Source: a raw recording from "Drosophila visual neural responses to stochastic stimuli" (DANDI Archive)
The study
The authors image neurons of the motion-detection circuit in the optic lobe of living fruit flies viewing visual stimuli. They alter ion channel expression in single cell types to ask how the timing of excitatory and inhibitory inputs sets the speed tuning of motion detection.

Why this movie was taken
It is one recording of many, made to measure visual responses of circuit cell types with and without manipulation. This is a female control fly (Mi4_GC6f, no manipulation listed). Mi4 neurons, inhibitory medulla inputs to the direction-selective T4 cells, carry GCaMP6f, which brightens as calcium rises. Two-photon imaging, 930 nm excitation; one greyscale fluorescence panel. The clip is an excerpt (raw frames 4629-5408 of 11369), 4 raw frames averaged per movie frame, 195 frames over 0-59.69 s (about 0.31 s each), assuming 13 Hz; a series header says 3 Hz, taken to be an error. Visual stimuli were used, but what was shown and when is not stored. Frames appear already motion-corrected (black margins and jumps possible), smoothed by 1 px, fixed contrast, enlarged 2x; no bleaching correction. Stripes or uniform flicker are probably stray stimulus light. Scale not recorded; orientation may be rotated or mirrored. The clip was not chosen for its content and may be uneventful.

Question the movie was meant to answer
Does fluorescence in the Mi4 neurons change over the clip, and if so where, when and how quickly?

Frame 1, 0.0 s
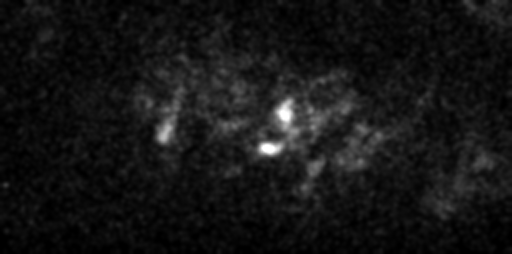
Mi4 neurons relay brightness signals through the fly's medulla, roughly one cell per visual column, so neighbouring arbors sample neighbouring points in space. From other work, each Mi4 receives lamina-derived input in the outer medulla, depolarises slowly and fairly persistently to light increments, and releases GABA in layer M10 onto T4 dendrites. That delayed inhibition, offset in space from faster excitation by Mi1 and Tm3, helps make T4 direction-selective, and its timing should influence which speeds T4 prefers. This control fly supplies the unmanipulated Mi4 response against which altered channel expression can be judged. GCaMP6f reports the calcium that follows depolarisation, with smoothing added by the indicator itself.

At this moment GCaMP6f signal is very uneven across the Mi4 processes: two neighbouring compact profiles are brightest, a third, elongated one is moderately bright, and a band of dim, patchy neuropil surrounds and extends beyond them. The bright profiles are probably terminals or thick neurite segments, though the layer cannot be assigned. They may hold more calcium, express more indicator, or simply fill more of the optical plane; one frame cannot separate these. Brightening and decay at a fixed site would point to calcium activity, whereas constant brightness would favour expression or structure.

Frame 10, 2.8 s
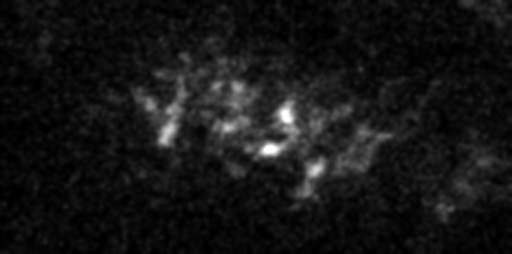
Calcium in the Mi4 processes falls briefly, then rises at several sites within about a second, so at least part of the earlier unevenness probably reflects activity rather than expression alone. The dip is shared: the bright pair, fork, small clustered profiles and neuropil beyond the pair are all lower by 0.6-0.9 s. The pair begins recovering at 1.2 s and is back near its starting level by 1.8 s. By then the forked process on one side, the small clustered profiles between it and the bright pair, and the short branch on the other side all exceed their starting level, and they stay raised through 2.8 s. The outlying neuropil also peaks near 2.2 s, then settles.

A plausible cause is a brightness decrease followed by an increase: reduced drive would lower Mi4 calcium, and a light increment would then depolarise columns viewing the brighter region. The sustained rise fits Mi4's known persistence, though slow indicator decay also contributes. Unequal gains argue against a simple illumination change. However, the tissue shifts slightly with the dip and back with the recovery, so focal movement could contribute, and stimulus timing is unknown.

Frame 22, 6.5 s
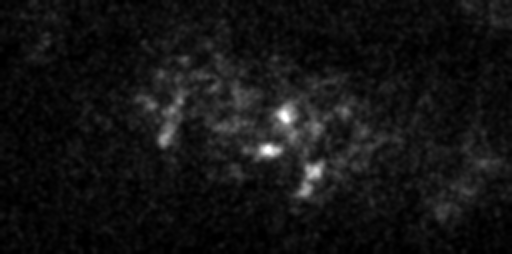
Calcium in the Mi4 processes now follows different time courses at different sites, so neighbouring arbors may be responding to different points in visual space. The small clustered profiles peak near 3.4 s, then fade, quickly at first, until they nearly merge with the dim neuropil by 6.5 s. The bright pair stays high through about 4.6 s, drops by 5.2 s and recovers only partly. The short branch, relatively dim at 3.4 s, strengthens by 4.0-4.6 s, dips, peaks near 5.8 s and falls again, while the forked process ends dimmer than at 2.8 s.

A brightness pattern that changes locally could produce this staggering, with each column's drive rising and falling separately. Differences in response gain or decay between cells could add to it. The branch's rise as the clustered profiles fade is hard to explain by uniform dimming or bleaching. However, both of its peaks coincide with the tissue being displaced the same way, and a small separate profile near the pair brightens with it at 5.8 s, so part of its time course may come from movement of the branch into the focal plane.

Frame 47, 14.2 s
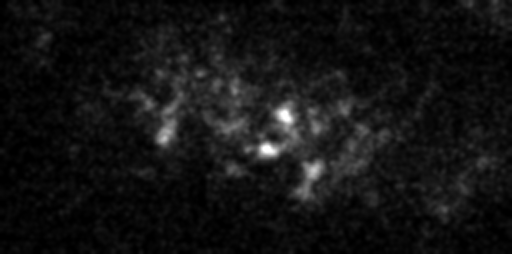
Calcium in the Mi4 processes falls further at every site, rebounds together within about a second, then sinks and recovers more locally. The pair, fork, clustered profiles and short branch all reach a trough near 6.8-7.4 s, and the pair and fork are strong again by 8.0 s. Fork and branch stay raised through 8.6-8.9 s, then both fade with the rest of the array toward 10.5 s. The fork's lower stem recovers by 11.7 s while the branch is still weak; by 12.9 s the branch has recovered sharply and the stem has dimmed. The clusters roughly double from 10.8 to 12.6 s. The pair's two members separate in time: one is strong again by 12.9 s, the other recovers further only by 14.2 s.

A widespread light decrement and increment would fit the first trough, and local increments the staggered recovery after 11 s. Recovery to earlier levels argues against bleaching. Both broad dips come with a small displacement, so movement may contribute. However, the pair's upper member and the branch are still weak at 11.7 s, after their position is restored, which favours a real loss of drive lasting over a second.

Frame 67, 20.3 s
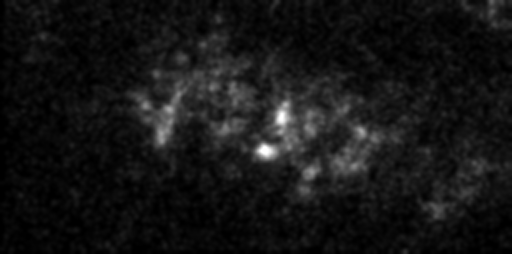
Calcium in the Mi4 processes dips repeatedly, but each dip and recovery involves a different set of sites. The bright pair, fork and branch weaken at 15.1 s and partly or fully recover by 16.3 s, while the clustered profiles hold or gain. At 16.6 s the fork, clusters and branch all drop for a single frame. The pair's upper member then surges to its brightest level yet at 17.8 s, with the lower member and the fork's lower stem, while the clusters and branch stay lower. Nearly all sites decline together to a trough near 19.4-19.7 s. The pair rebounds strongly by 20.3 s, joined by patchy neuropil beside the branch; the branch does not regain its 16.3 s level.

Local light increments reaching the pair's columns near 17.8 s would fit, since the tissue's position is steady then; the 19.4-19.7 s trough, also without displacement, could be a widespread decrement. The irregular intervals give no sign of a fixed repeat. A clear displacement near 16.0 s coincides with the high in the branch, so that peak, and the drop after it, may be partly optical.

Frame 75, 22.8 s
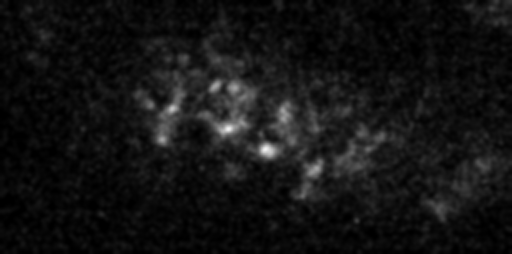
Calcium in the Mi4 processes passes through a staggered sequence, with the small clustered profiles beside the fork gaining as the bright pair loses. The elongated profile of the cluster, low at the 19.7 s trough, strengthens gradually; its neighbouring puncta follow mainly after 22.2 s, and both are among the brightest sites by 22.8 s. The short branch rises to a peak near 21.8 s and fades within a second, while the patchy neuropil next to it dims from its 20.3 s level. In the pair, the upper member weakens gradually and then falls further at 22.8 s; the lower stays strong through 22.5 s and dips in the same frame, alongside the fork's lower stem.

Local light increments reaching different columns at different times would explain this order. The branch's return shows that its earlier decline was reversible, which weakens lasting focal drift as its cause. The clustered profiles rise during the latest dip, so that dip is not a uniform loss of drive, although a small focal shift could still favour them over the pair.

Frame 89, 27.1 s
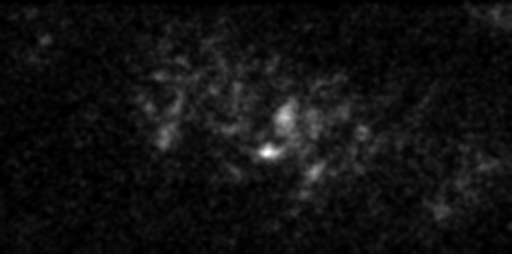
Calcium in the Mi4 processes holds across the clustered profiles and fork for about 3 s, then falls there within a second while the bright pair stays active. The pair's upper member recovers partly from its 22.8 s dip by 24.3 s and stays raised, while the lower, weakest at 23.1 s, is strong again by 23.4 s apart from modest dips. The clustered profiles dim near 24.3-24.6 s but regain their earlier peak at 25.8 s, when the fork is still active and the short branch is rising to a brief high at 26.2 s. The clusters then lose about half their signal by 26.8 s and nearly merge with the neuropil by 27.1 s; the fork weakens in step.

A light decrement in the columns of the clustered profiles and fork, while the pair's columns stay driven, would fit. The fall over about a second is compatible with a fairly abrupt loss of drive followed by GCaMP6f decay. Most of it precedes the small displacement at 27.1 s, although the upper profile also broadens then, so a focal shift may exaggerate the final contrast.

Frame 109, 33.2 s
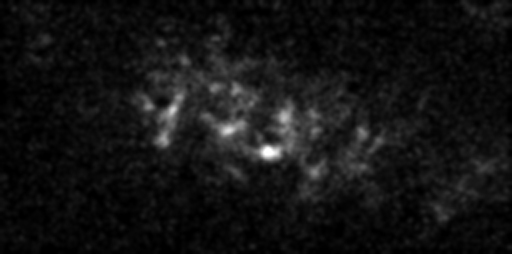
Calcium in the Mi4 processes stays low in the fork and clustered profiles for over 3 s, the bright pair joins them, and activity then returns in a different spatial pattern. The pair is still active at 28.0 s but drops within one frame at 28.3 s; its lower member partly returns, while the upper keeps sinking. Fork and short branch drift to their lowest near 29.5-31 s. At 31.7 s the fork, its side arm, the elongated clustered profile and the branch brighten together within a single frame. The branch falls back by 32.3 s, while fork and clusters go on gaining and by 33.2 s are well above their 27.1 s levels. The pair's lower member regains full strength; the upper member and branch end below their starting levels.

Low light drive over most of the array, followed by an increment mainly in the fork and cluster columns, would fit. The trough outlasts GCaMP6f's expected decay, whereas the 31.7 s onset is fast enough to suggest an abrupt increment. Displacement accompanies the pair's 28.3 s drop but not the 31.7 s rise, and the upper member's failure to recover argues against uniform refocusing.

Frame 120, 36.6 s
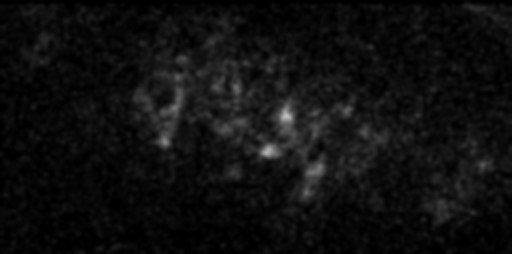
Calcium in the Mi4 processes stays high for most of this interval while the short branch joins in, then falls rapidly at nearly every site. The branch, dim at 33.2 s, strengthens to a peak around 35.4-36.0 s, while patchy neuropil beyond it fades. The fork, small clustered profiles and pair's lower member weaken modestly by 34.5-35.1 s and recover by 36.0 s. By 36.6 s the clusters almost merge with the neuropil, the fork is faint, and the lower member and branch are much weaker: these sites lose roughly 35-50% of their signal, the pair's upper member only about 20%.

A widespread light decrement would fit. The fall takes about 0.6 s, compatible with abrupt loss of drive followed by GCaMP6f decay, which has a half-time of about 0.3 s in vitro at 20 °C (PMC10234427), and unlike the slow sinking near 30 s. The fork also looks thinner, so a focal shift may contribute, but the array is not displaced. The upper member's smaller loss and the little change in dim outlying neuropil argue against uniform dimming.

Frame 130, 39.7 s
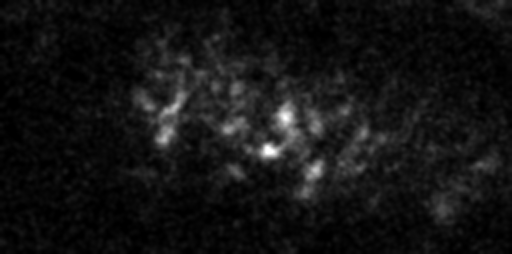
Calcium in the Mi4 processes sinks a little further to 36.9 s, stays low for about 2 s, then climbs at nearly every site within about a second. After a slight return at 37.2-38.2 s, the bright pair and short branch dip again at 38.5 s, and the clustered profiles remain faint through 38.8 s. The pair's lower member begins recovering by 38.8-39.1 s. By 39.7 s the upper member, fork, clusters, branch and patchy neuropil beyond the pair have all strengthened.

The trough outlasts GCaMP6f's expected decay, so Mi4 drive probably stayed low rather than dipping briefly. A widespread light increment could then have depolarised many columns nearly together; the lower member's slight lead may reflect local contrast or higher gain. Tissue without labelled processes brightens only a little, far less than the labelled sites, so stray stimulus light cannot explain the rise. A displacement accompanies the 38.5 s dip and has gone by about 39.1 s, so refocusing may add to the start of the recovery, but most of the gain comes after position is restored.

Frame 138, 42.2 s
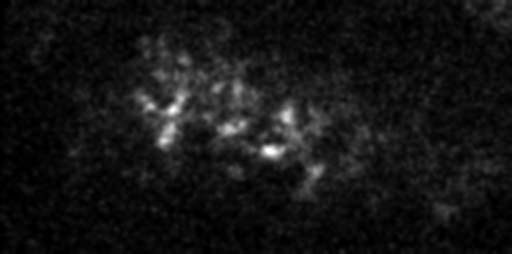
Calcium in the Mi4 processes dips again after only a brief high, then recovers most strongly in the fork and clustered profiles. The bright pair and fork are still strong at 40.0 s. By 40.6 s the pair's lower member has dropped sharply, with the upper member, short branch, small clustered profiles and neuropil beyond the pair also weaker, whereas the fork's stem holds most of its signal. Both pair members recover from 41.2 s and are strong again by 41.8 s, although the upper drops back in the last frame. The clusters return over the same time and by 42.2 s exceed their 39.7 s level, as do the fork's stem and side arm. The short branch and the neuropil beyond it stay weak.

A brief, widespread light decrement followed by increments mainly in the fork, cluster and pair columns could explain this. Fine processes blur during the dip and sharpen afterwards, and a small displacement follows the first loss, so focal movement probably exaggerates it. The branch's continued weakness suggests local differences in drive, but lasting movement of that process out of focus could do the same.

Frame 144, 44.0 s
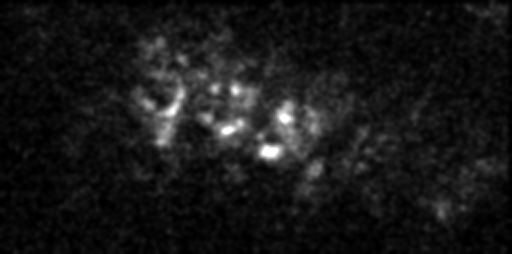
Calcium in the Mi4 processes keeps building in the bright pair's lower member, while the clustered profiles hold steady and then jump. The upper member regains its signal at once and peaks at 42.8-43.1 s, weakens by 43.4 s and is fully back by 44.0 s. The clustered profiles change little through 43.7 s, then brighten sharply at 44.0 s, together with the upper member and the fork's upper arm. The fork's lower stem dims from 43.7 s and does not join this rise, and the short branch stays weak.

A light increment reaching the cluster and upper-member columns near 44.0 s, on top of sustained drive to the lower member, would fit. The clusters' jump within about 0.3 s is fast enough for GCaMP6f onset. The puncta look sharper at 44.0 s, so slight refocusing may add to it, but the array is not displaced and the lower stem's failure to rise argues against a uniform change. The split within the fork may still be optical, or mean that it contains processes of more than one cell.

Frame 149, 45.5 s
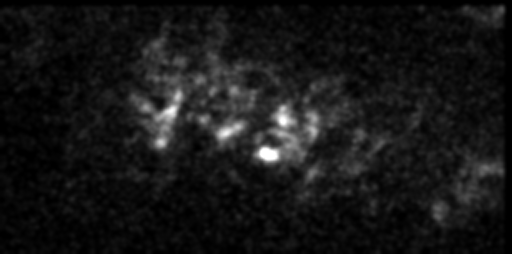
Calcium in the Mi4 processes reaches its highest level so far in the pair's lower member, the elongated clustered profile, the fork's upper stem and the neuropil beside the upper member, between 44.3 and 45.2 s. The cluster's sites then separate modestly. Its upper puncta fade after 44.6 s and by 45.5 s have lost about a third of their signal, though they stay above their troughs. The elongated profile below them holds close to its peak through 44.9 s and loses less. The fork's lower stem regains some signal from 44.6 s and gives most of it back by 45.5 s; the short branch stays weak.

Broad light increments reaching most columns together would fit this high, followed by a decrement that reaches the puncta's column slightly first. The cluster may therefore include processes of more than one cell, or compartments with different calcium decay. The lower member and the brightest part of the elongated profile are at the display limit, which hides changes there, and the frame shifts by 45.5 s, so focal movement may contribute to the late fading. The puncta's decline begins before that shift.

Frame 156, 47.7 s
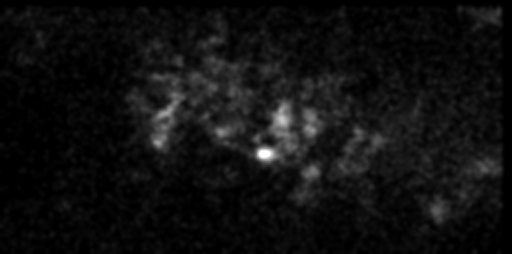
Calcium in the Mi4 processes falls in steps, reaching the elongated clustered profile and bright pair before the fork. The elongated profile is still bright at 46.2 s; it drops by 46.8 s, recovers little and is faint by 47.7 s. Both pair members also lose signal by 46.8 s, and the lower partly rebounds at 47.1-47.4 s before weakening again. The fork's upper stem and side arm instead stay bright through 47.4 s, then dim within about 0.3 s, the side arm almost disappearing. The short branch stays weak, while patchy neuropil beyond it is raised from 46.2 to 47.4 s.

A light decrement reaching the cluster and pair columns about a second before the fork's would fit. The fork's final drop, roughly 40% in one frame, is close to the limit of GCaMP6f decay, so drive probably stopped abruptly. The tissue lies displaced from about 46 s, so a focal shift may contribute, especially to the outlying neuropil, but its offset changes little at the fork's drop and the different timings argue against uniform dimming.

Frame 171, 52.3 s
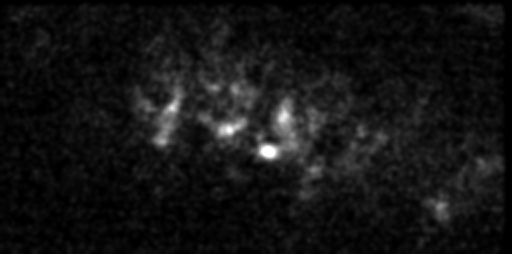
Calcium in the Mi4 processes rebounds briefly, sinks for about two seconds in the fork and clusters, then returns most strongly in the clustered profiles. The fork, its side arm and both pair members strengthen by 48.6 s, weaken at 49.2 s and partly return at 49.5 s. The fork and elongated clustered profile are lowest near 50.2-51.1 s, while the pair's lower member stays bright. The elongated profile then recovers by 51.7 s and is much brighter by 52.3 s; the upper puncta reappear a frame later, at 52.0 s. The fork regains signal, whereas the pair's upper member peaks at 51.4 s and, with the neuropil beside it, weakens as the clusters rise.

A short light increment, a period of low drive and then increments mainly in the cluster and fork columns would fit. The elongated profile's slight lead over the upper puncta again allows for separate cells or compartments. The trough coincides with a clear displacement at 50.2-50.8 s, largely gone by 51.7 s, so movement may deepen it and refocusing may start the recovery. Continued cluster gains afterwards, with the upper member losing, argue against a uniform change.

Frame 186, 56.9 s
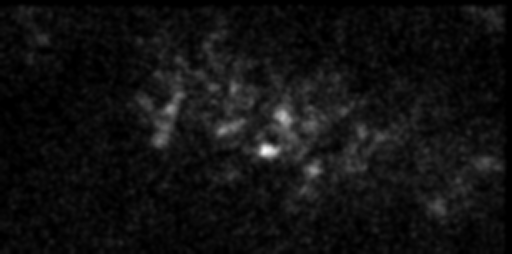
Calcium in the Mi4 processes stays high in the clustered profiles and fork for almost 4 s, then falls at most sites in under a second. The elongated clustered profile remains bright through 56.3 s and the upper puncta stay visible, so their late rise was not just a momentary refocusing. The bright pair weakens by 54.8-55.4 s, its members losing about a quarter or more of their signal, and rebounds at 56.0 s while the cluster changes little. At 56.6 s the elongated profile and fork drop within one frame; by 56.9 s the puncta nearly merge with neuropil and the pair's lower member is weaker.

Sustained light drive to the cluster and fork columns, followed by a widespread decrement, would fit; the plateau outlasts GCaMP6f decay and suits Mi4's known persistence. The pair's separate dip, with the tissue steady, favours local differences in drive. The head of the short branch brightens as the others fall, arguing against uniform dimming. However, the pair's upper member also becomes more compact, so a focal shift could explain part of this pattern.

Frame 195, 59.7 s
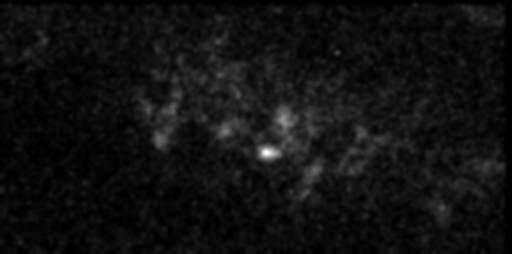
Calcium in the Mi4 processes stays low at most sites for nearly 3 s after the last fall, with only the bright pair partly recovering at the end. The elongated clustered profile remains faint, its upper puncta do not reappear, and the fork ends weaker. The pair's upper member holds through 57.2 s, dims by 57.8 s, is lowest at 58.2-58.5 s and recovers only slightly. The lower member declines gently to 57.8 s, drops at 58.2-58.5 s and has regained most of its 57.2 s level by 59.7 s.

The trough outlasts GCaMP6f decay, so drive to the cluster and fork columns probably stayed low, while the pair's columns lost it later and regained some. A marked displacement at 57.8 s precedes the pair's low, so movement may deepen it. The head of the short branch loses its compact peak in that same frame, so its earlier brightening may be partly a matter of focus.

Over the clip, Mi4 fluorescence changes repeatedly, within about 0.3 s to several seconds, sometimes broadly and often site by site. Local visual drive is a likely cause, but without stimulus times, response latency and speed tuning cannot be read out.

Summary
Mi4 neurons carry brightness signals through the medulla and, from other work, inhibit T4 dendrites with GABA (PMC5435463), providing delayed, spatially offset inhibition for direction selectivity. GCaMP6f here reports their calcium, slowed by indicator kinetics. Calcium rose and fell repeatedly at fixed sites throughout the 60 s. Most sites dipped together near 0.9, 7.1, 10.5 and 19.7 s, and stayed low for several seconds around 27-31 s. A fast, widespread fall at 36.0-36.9 s was followed by a trough of about 2 s and a nearly synchronous rise by 39.7-40.0 s. The pair, clusters and fork reached a broad high at 44.3-45.2 s. The clusters fell by 46.8 s, were high again from about 52 to 56.3 s, and most sites ended low, with the pair partly recovering. A component shared across the array makes up about half of the variation, and three other control flies show similar shared changes. Changing light drive probably explains much of this, but movement and focal shifts contribute, most clearly in the short branch.

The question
Yes: fluorescence changes in the labelled Mi4 processes, and the movie answers the question partly. The fork, clustered profiles, bright pair and short branch all vary. The clearest broad changes are the fall from 36.0 to 36.9 s, when most sites lose roughly 40-55% of their signal without displacement, and the rise from about 38.8 to 40.0 s. Single onsets and losses can be as fast as one 0.3 s frame (31.7, 44.0, 47.7 and 56.6 s). Clear local differences, with the tissue steady, are the pair's surge at 17.8 s while the clusters do not rise, and the pair's dip at 54.8-55.4 s while the clusters stay high. The short branch ends weaker than it began, but its signal follows tissue displacement, so it is poor evidence for local drive. Stimulus times are missing and the brightest profiles reach the display limit. Visual latency, tuning and true calcium amplitudes therefore cannot be measured.

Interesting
1. The upper puncta and elongated profile within the cluster mostly rise and fall together, but separate briefly (44.6-46.2 s and 51.4-52.0 s). They may belong to different Mi4 cells or to compartments with different calcium handling. Confidence is low that they are separate. Sparse labelling with volumetric imaging would tell.

2. The pair's lower member often stays bright or recovers early while neighbours are low (39.1 and 50.8 s). It may have stronger drive, higher gain or more indicator, and the display limit hides some of its changes. Confidence is low to moderate. Mapping each site's receptive field while imaging a co-expressed calcium-insensitive red protein would separate these.

3. Several broad dips coincide with displacement (6.8, 10.5, 38.5 and 57.8 s), whereas those at 19.7 and 36.6 s do not. Movement may simply mimic some calcium loss, or fly behaviour may change both position and Mi4 activity. Confidence is low, particularly for a behavioural effect. Imaging the same red marker while tracking behaviour, in darkness and under repeated known stimuli, would separate focus, behavioural state and visual drive.

